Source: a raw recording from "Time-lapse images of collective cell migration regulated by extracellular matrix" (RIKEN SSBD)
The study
The authors seed human bronchial epithelial (NHBE) or MDCK (dog kidney epithelial) cells sparsely or as stencil-shaped patches and film them to test how extracellular matrix affects collective migration. Conditions across the collection are a printed fibronectin zone or none, a Matrigel cover or none, and Matrigel locally carved with magnetic beads before imaging.

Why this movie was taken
It is the covered condition for MDCK patches; a companion recording shows a triangular patch with no Matrigel cover. Cells were seeded on a dish as a triangle through a PDMS stencil, since removed, and covered with growth factor-reduced Matrigel (a basement-membrane gel) before imaging. Cell type and condition are taken from the dataset names. Greyscale phase contrast, no fluorescent marker, single panel, 4x objective, Keyence BZ-X700 with stage-top incubator; 5.66 µm per pixel, field 3623 x 2718 µm. 500 frames, 10 min apart (every second frame of 1000 recorded at 5 min), 0 to 83 h 10 min. Time 0 is the start of recording; its delay after seeding is unknown. No stimulus during recording is documented. Contrast is fixed (gamma 0.8). Round dark objects in early frames are probably air bubbles. At this magnification fine subcellular detail is limited.

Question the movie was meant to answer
How do the outline of a triangular MDCK patch and the cells within it behave over time under a Matrigel cover?

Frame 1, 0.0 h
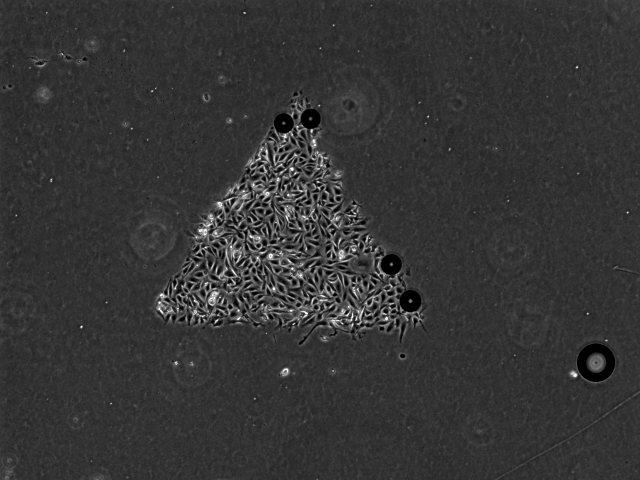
MDCK cells are kidney-tubule epithelial cells that normally form a cohesive sheet. Cadherin junctions coupled to actomyosin carry tension from cell to cell, integrins grip the matrix, and division adds cells until crowding restrains it. In uncovered MDCK sheets, a free edge usually prompts border cells to extend lamellipodia and lead their neighbours outward, often as fingers. Here the PDMS stencil has left a patch about 1.5 mm across with free edge on all three sides, but a laminin- and collagen IV-rich gel now lies over it. The cells therefore meet matrix on their upper surface as well as the dish below, and the gel may act as an adhesive, polarity-setting or mechanical cue. The movie asks whether the patch spreads, holds its shape or reorganises.

At the start the patch still keeps the stencil's triangle, with almost no cells outside it, so little outward migration has occurred. The cells touch but have not settled into a tight cobblestone sheet: many are spindle-shaped, with neighbours pointing in different directions and no obvious patch-wide alignment. Along the base and the nearby corner, some border cells already extend thin processes into free space. Scattered bright, rounded cells are probably dividing or poorly attached; a single frame cannot separate these.

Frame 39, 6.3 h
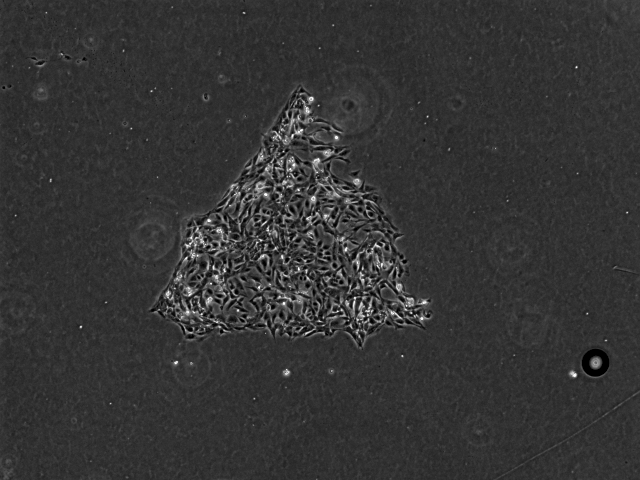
Border cells have begun pulling outward under the gel, but the three sides respond differently, so the patch is reshaping more than it is spreading evenly. Its area grows by about 14%, nearly all of it in the first 4 h. Within the first hour or two, tapered cells project from the right flank. By 6.3 h the middle of that flank has moved out by roughly 120–150 µm, while the stretch beside the right corner lags and strands near the apex reach out around deep, open bays. The upper left edge stays straight, with cells lying along it, although a shoulder lower on that side moves out by about 60 µm. The base advances only by tens of micrometres, its border scalloped between pointed cell groups. These smooth arcs between anchored points suggest that neighbours stay coupled and carry contractile tension, probably through actomyosin, while leading cells grip the matrix.

Inside, gaps open between elongated cells, from about 2% to 6% of the patch. Outward pull and local contraction probably stretch the tissue faster than division can fill it. Bright, rounded cells become somewhat more common by about 4 h; division, detachment and death all remain possible.

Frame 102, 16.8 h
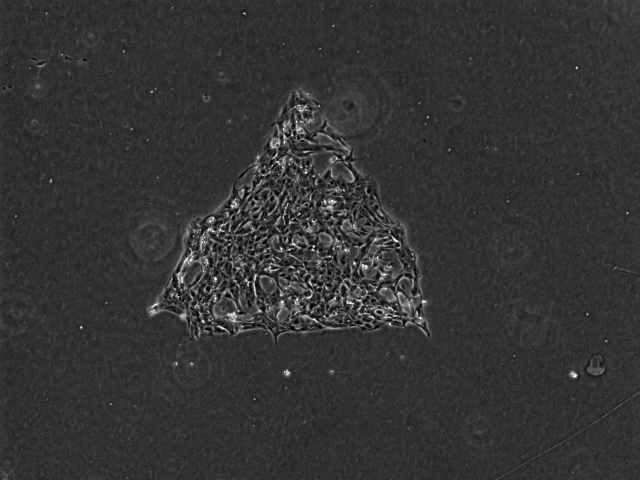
The patch has stopped gaining area, and its cells are gathering into a network of dense bundles around open spaces. Until about 10 h, strands near the apex still reach outward and join the neighbouring border, turning the open bays into enclosed gaps. Border cells then align along the edge, the notch beside the right corner fills, and the ragged right flank straightens into a continuous rim. Along the base, a pointed group near the right end draws back by roughly 90 µm, leaving a smoother margin slung between a few persistent points, including the corners.

Inside, some gaps grow into round or oval openings about 100 µm across, bordered by curved, aligned cells, while cells between them pack more tightly. Open spaces cover roughly a tenth of the patch from about 9 to 15 h. Because they widen with little edge advance, and the patch even loses 1–2% of its area after 10 h, contraction and cell regrouping now explain them better than the outward stretching suggested earlier. Probably, actomyosin tension passes through cell junctions to the remaining matrix anchors, with the gel perhaps favouring cell–cell bundling over spreading. Division may add to the crowding, and very flat cells could still cover some openings.

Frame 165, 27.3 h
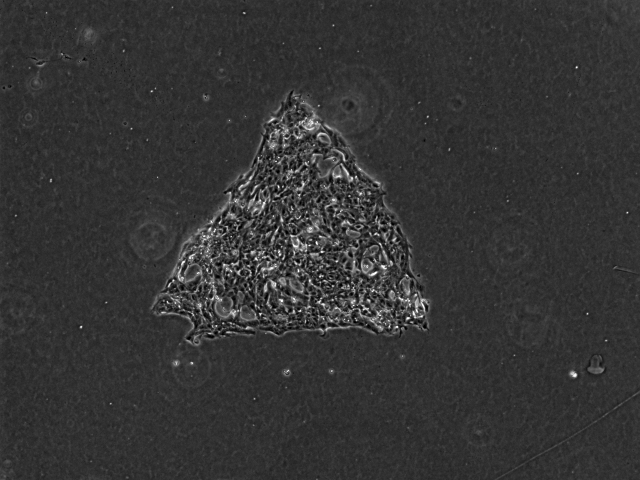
The patch is now filling itself in rather than spreading: its triangular outline holds nearly the same area while cells close many of the internal gaps. Openings behind the right flank below the apex shrink and the strand-bounded bay on the left flank fills. By about 22 h, much of the interior has changed from long, spindle-shaped cells around holes to smaller, more closely packed ones. The open network in my last note was therefore partly transient. Division within a nearly fixed outline, plus crawling into gaps, probably explains the filling; individual divisions cannot be resolved.

Tension at the border still seems to be balanced by local anchors. The pointed group midway along the base recedes late in the interval, whereas cells near the left corner still span a concave arc between two points.

A few openings persist as rounded, bright-rimmed spaces. They could be unfilled gaps or early fluid-filled lumens, which MDCK cells form in Matrigel; phase contrast cannot distinguish these yet.

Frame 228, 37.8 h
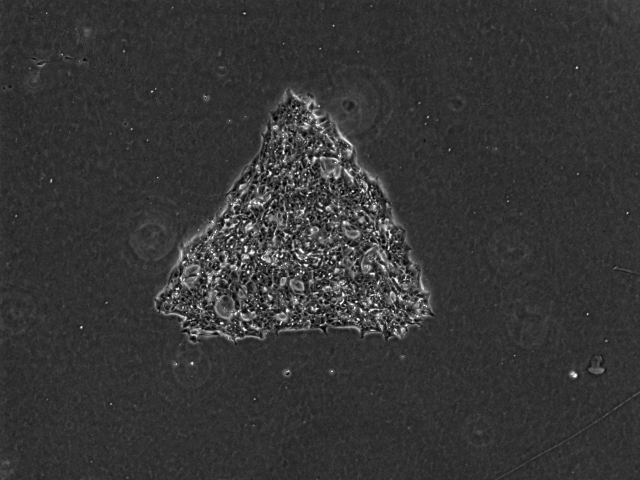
The patch is becoming a denser, more continuous epithelium while its triangle grows by only about 3%. Cells that were still spindle-shaped in places now pack into a finer, more uniform mosaic, while the oval gap below the apex and one of two neighbouring gaps near the base close. The large opening in the lower right shrinks and breaks up. Division within a confined area, with cells sliding into free space, remains the likeliest cause. Bright, rounded cells become more numerous, consistent with mitosis or with crowded cells rounding up or being extruded.

At the border, cells fill most of the concave bay beside the left corner, and the left flank's step smooths out. Short points now stud the base and lower right flank, separated by shallow arcs, and the right flank moves out by about 20 µm. Border cells therefore grip, probe and creep forward slowly, without any finger leading an advance.

Several rounded openings persist, including one about 100 µm wide near the left base. Closure of the others suggests many were simple gaps; whether the survivors are lumens stays unresolved.

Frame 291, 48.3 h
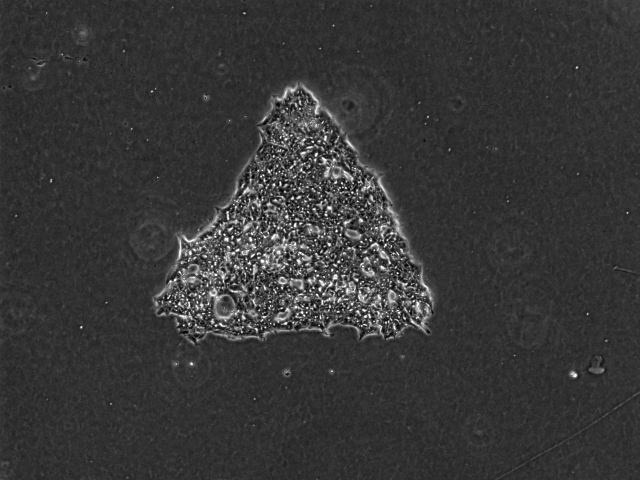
The patch is compacting into a crowded epithelium and, at the same time, slowly expanding again: its area grows by about 4–5%, an average edge advance of roughly 1 µm/h. Small, bright-centred cells become common first in the upper and central interior, by about 43 h, and then toward the base by about 47 h. They are too numerous and evenly spread for most to be mitotic, so I would revise my earlier emphasis: many are probably tightly packed, taller or domed cells that refract more light. Continued division in a patch that grows more slowly than its cell number would explain both crowding and creep.

Neighbours also squeeze the opening below the apex into an irregular fold and then a small ring, and narrow the lower-right one. The left-base space, by contrast, stays round and about 110 µm wide, which favours a stable cavity, perhaps fluid-filled, though phase contrast cannot prove it.

At the border, the apex broadens and moves out by about 40 µm, and the upper right margin by a similar amount. A left-flank point extends by some 60–80 µm, mostly by 44 h, leaving a concave arc beside it. Leading cells still pull, but tension along the rim probably restrains their neighbours.

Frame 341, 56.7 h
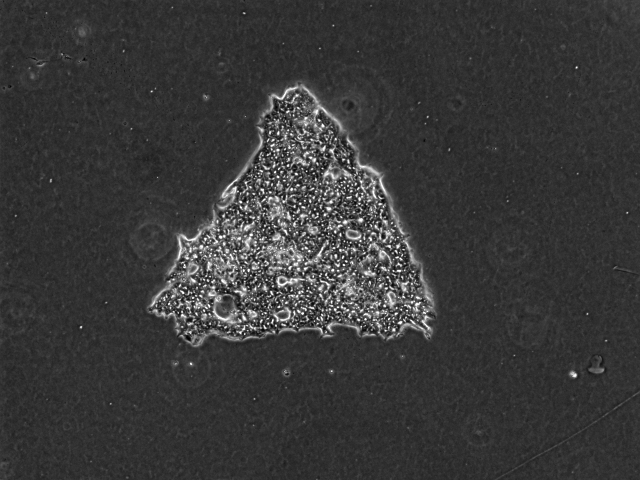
The MDCK patch is still maturing while its edge creeps outward: cells settle into a finer, more even cobblestone as the triangle gains about another 3% in area, without a finger. Elongated cells remaining near the apex and base give way to small, bright-centred cells, consistent with continued crowding and increasing height. Hazy areas across the middle and lower interior blur individual boundaries, so some tissue may be stacking or lifting out of focus; doming is another possibility.

The openings now differ in fate. The left-base cavity keeps its width, and the oval space nearer mid-base and one right of centre gain crisper rims, whereas cells invade the lower-right opening until it has little clear interior. Stable, cell-lined borders fit early lumens or persistent holes. A thin bright line right of centre from about 54 h may be a new fold or cleft.

On the left flank, a spindle-shaped cell or strand projects from about 50 h, then arches alongside the margin over a narrow inlet, forming a roughly 100 µm lobe. A shoulder becomes sharper on the upper right, and the left corner extends by about 30 µm. Leading cells still pull, probably against rim tension, without recruiting a broad advance.

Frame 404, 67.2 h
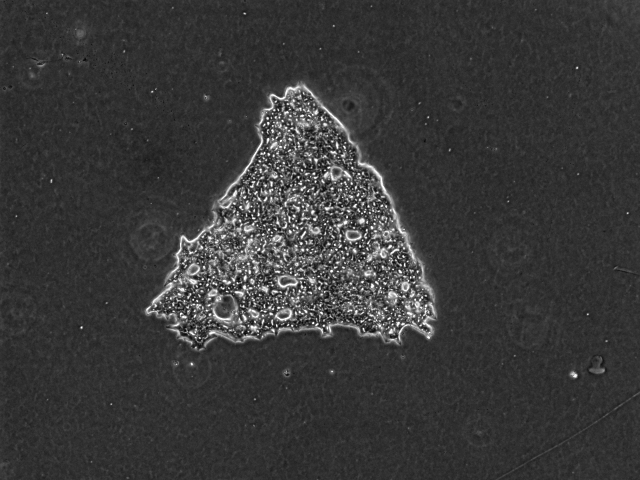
The patch's slow expansion ends at about 63 h, and cells now mainly refine the epithelium and its cavities. Outline and mosaic settle together, which fits crowding that restrains further division and spreading, though neither is measured directly. The hazy patches across the middle fade by about 62 h, with those toward the left fading later. The bright line right of centre is gone by about 58 h. It was therefore a transient fold or cleft, and my suggestion of lasting stacking or doming is weakened; cells may have re-sorted into a more even layer.

Surviving spaces become better defined. The one above mid-base loses its narrow tail by about 62 h and rounds into a bean-shaped opening roughly 110 µm long. The small ring inside the upper right shoulder sharpens; it is what remains of the bay that strands enclosed at about 10 h, so it began as trapped free space. The left-base cavity widens slightly, to about 130 µm. Smooth, persistent borders favour lumens, but open holes remain possible.

On the left flank, the strand's tip meets the neighbouring margin, closing the inlet into a slit and straightening the border. Border cells also smooth the right flank, probably through actomyosin tension along the rim. Short anchored points persist along the base.

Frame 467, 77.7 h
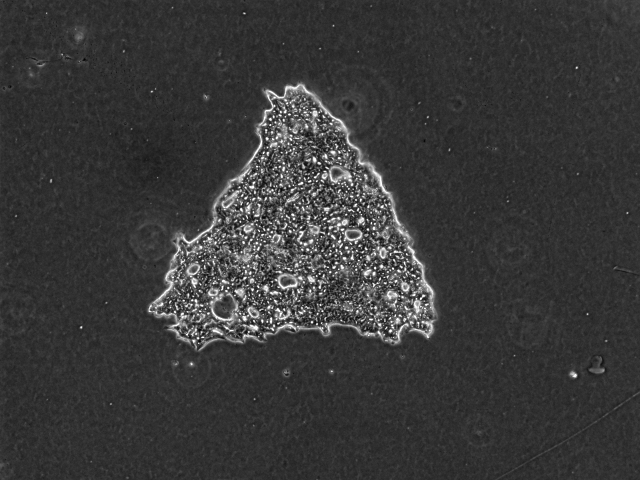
The MDCK patch is still remodelling its cavities although its area hardly changes, so this is a slow, dynamic steady state rather than a frozen sheet. Cells close the bright-rimmed space beside the middle-left base: it contracts to a small ring by about 71 h and is gone by about 74 h, either filled by neighbours or collapsed. A crisp rim therefore does not prove a stable lumen. Meanwhile the opening inside the upper right shoulder widens from about 60 to 90 µm, the left-base cavity to about 140 µm, and the slit trapped behind the left-flank strand becomes a clear, elongated space. Fluid secretion or tension pulling cells apart could cause any of these. The slit's origin shows that a rimmed space can begin as free space enclosed by border cells rather than as a lumen formed within the sheet. The mid-base cavity persists.

Border cells turn the right flank and lower left margin from smooth to finely scalloped, and a point left of the apex extends by roughly 30 µm. Local gripping and rim tension probably still compete, without an advancing finger.

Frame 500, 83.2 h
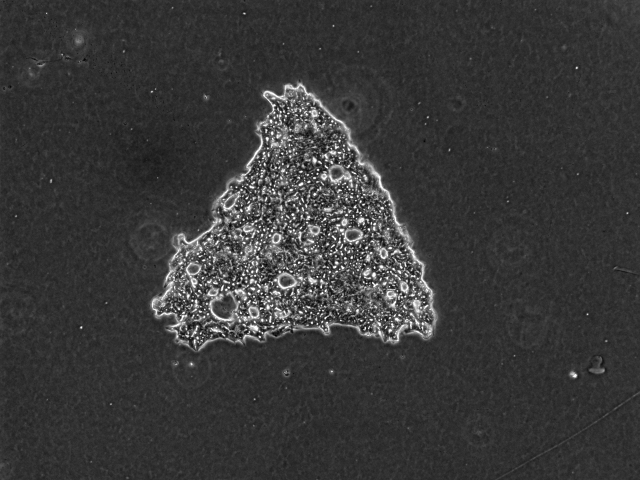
The MDCK patch ends the recording in the same slow steady state: cells reshape cavity walls and border points while the triangle neither spreads nor collapses. The cavity inside the upper right shoulder holds at about 90 µm, so its earlier widening has stopped, and the mid-base space becomes rounder. The left-base cavity keeps widening, to about 150 µm, with a notched wall. Rounding and widening fit tension in the surrounding cells or fluid pressure inside a lumen; without polarity markers, neither is proved.

At the border, the left corner blunts and draws back by roughly 20 µm, the left-flank point becomes a rounded lobe, and another lobe swells from the upper left flank after about 80 h, as if grip locally yields to contraction.

Over 83 h, this covered patch grew by only about a third, in an early burst and a slow later creep, and put most of its activity into filling gaps and compacting. The uncovered companion patch, from a similar starting area, roughly tripled in 14.75 h, so the cover probably restrains spreading by confinement or adhesion; one patch per condition cannot establish the cause.

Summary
MDCK cells share tension through cadherin junctions and actomyosin, grip matrix through integrins, and divide until crowded. Under Matrigel, this patch grew by only about a third in 83 h, in two phases. At 0 h spindle-shaped cells filled the stencil triangle. By about 6 h border cells had bulged the middle of the right flank outward, adding about 14% to the area, and strands near the apex enclosed bays by about 10 h. Area then stayed nearly level until about 27 h. From 9 to 15 h, contraction had probably gathered cells into bundles around openings covering roughly a tenth of the patch, within a rim slung between anchored points. From about 17 to 45 h cells closed most openings, probably by division and crawling into gaps. By 48 h they formed a crowded mosaic of small, bright-centred cells, probably taller or domed. From about 27 to 63 h the edge crept outward at roughly 1 µm/h, adding about another 13%. Outline and mosaic then levelled off together, and until 83.2 h cells mainly rearranged locally: some cavities closed, others widened or rounded, and border points extended or withdrew. The patch remains a coherent triangle.

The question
The movie answers this well for behaviour and partly for cause. The patch keeps three recognisable corners and sends out no sustained finger. Comparing 0 and 16.8 h shows the right-flank bulge and the change from spindle-shaped cells to bundles around gaps. The 48.3 h frame shows the filled, compact interior and a broader apex, and the 67.2 and 83.2 h frames show a nearly steady outline with continuing changes at cavities and border points. In the uncovered companion recording, a patch of similar starting area roughly tripled in 14.75 h and lost its sharp corners, its edge advancing at about 25 µm/h, close to the 30 µm/h reported for freely expanding MDCK sheets (PMC7498264). The covered patch gained about 14% in the same time. This supports restraint by the cover, but there is one patch per condition and their starting cell states differ. The border did not fold inward as MDCK sheets do between two collagen gels; that folding fails when one surface is collagen-coated glass (PMC4149355), which fits a patch held between dish and gel. Individual divisions, cell tracks, height and polarity cannot be resolved.

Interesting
1. A cavity near the left base keeps its place from 16.8 to 83.2 h while neighbours close. It narrows from about 120 to 95 µm wide by 37 h, then widens to about 150 µm. It could be a fluid-filled lumen or a hole pulled open by tension. Two other cavities, inside the upper right shoulder and beside the left flank, began as free space enclosed by border strands, so a lumen cannot be assumed. Confocal imaging with podocalyxin, ZO-1 and collagen IV, plus a dye-penetration test, would distinguish them.

2. The tissue opens into a network before refilling. Contraction may outpace division at first, with proliferation and crawling closing gaps later. The sequence is clear, the mechanism moderately likely. Nuclear tracking, with blebbistatin or a cell-cycle inhibitor added at different times, would separate these processes.

3. The base stays scalloped, with a mid-base point holding its place from 48.3 to 83.2 h, while the upper right flank is smoother. Local matrix anchors may resist rim tension; uneven gel or residue from the stencil could also explain it. I hold this tentatively. Traction microscopy, rim laser cuts, paxillin and matrix imaging, and replicate patches would test it.

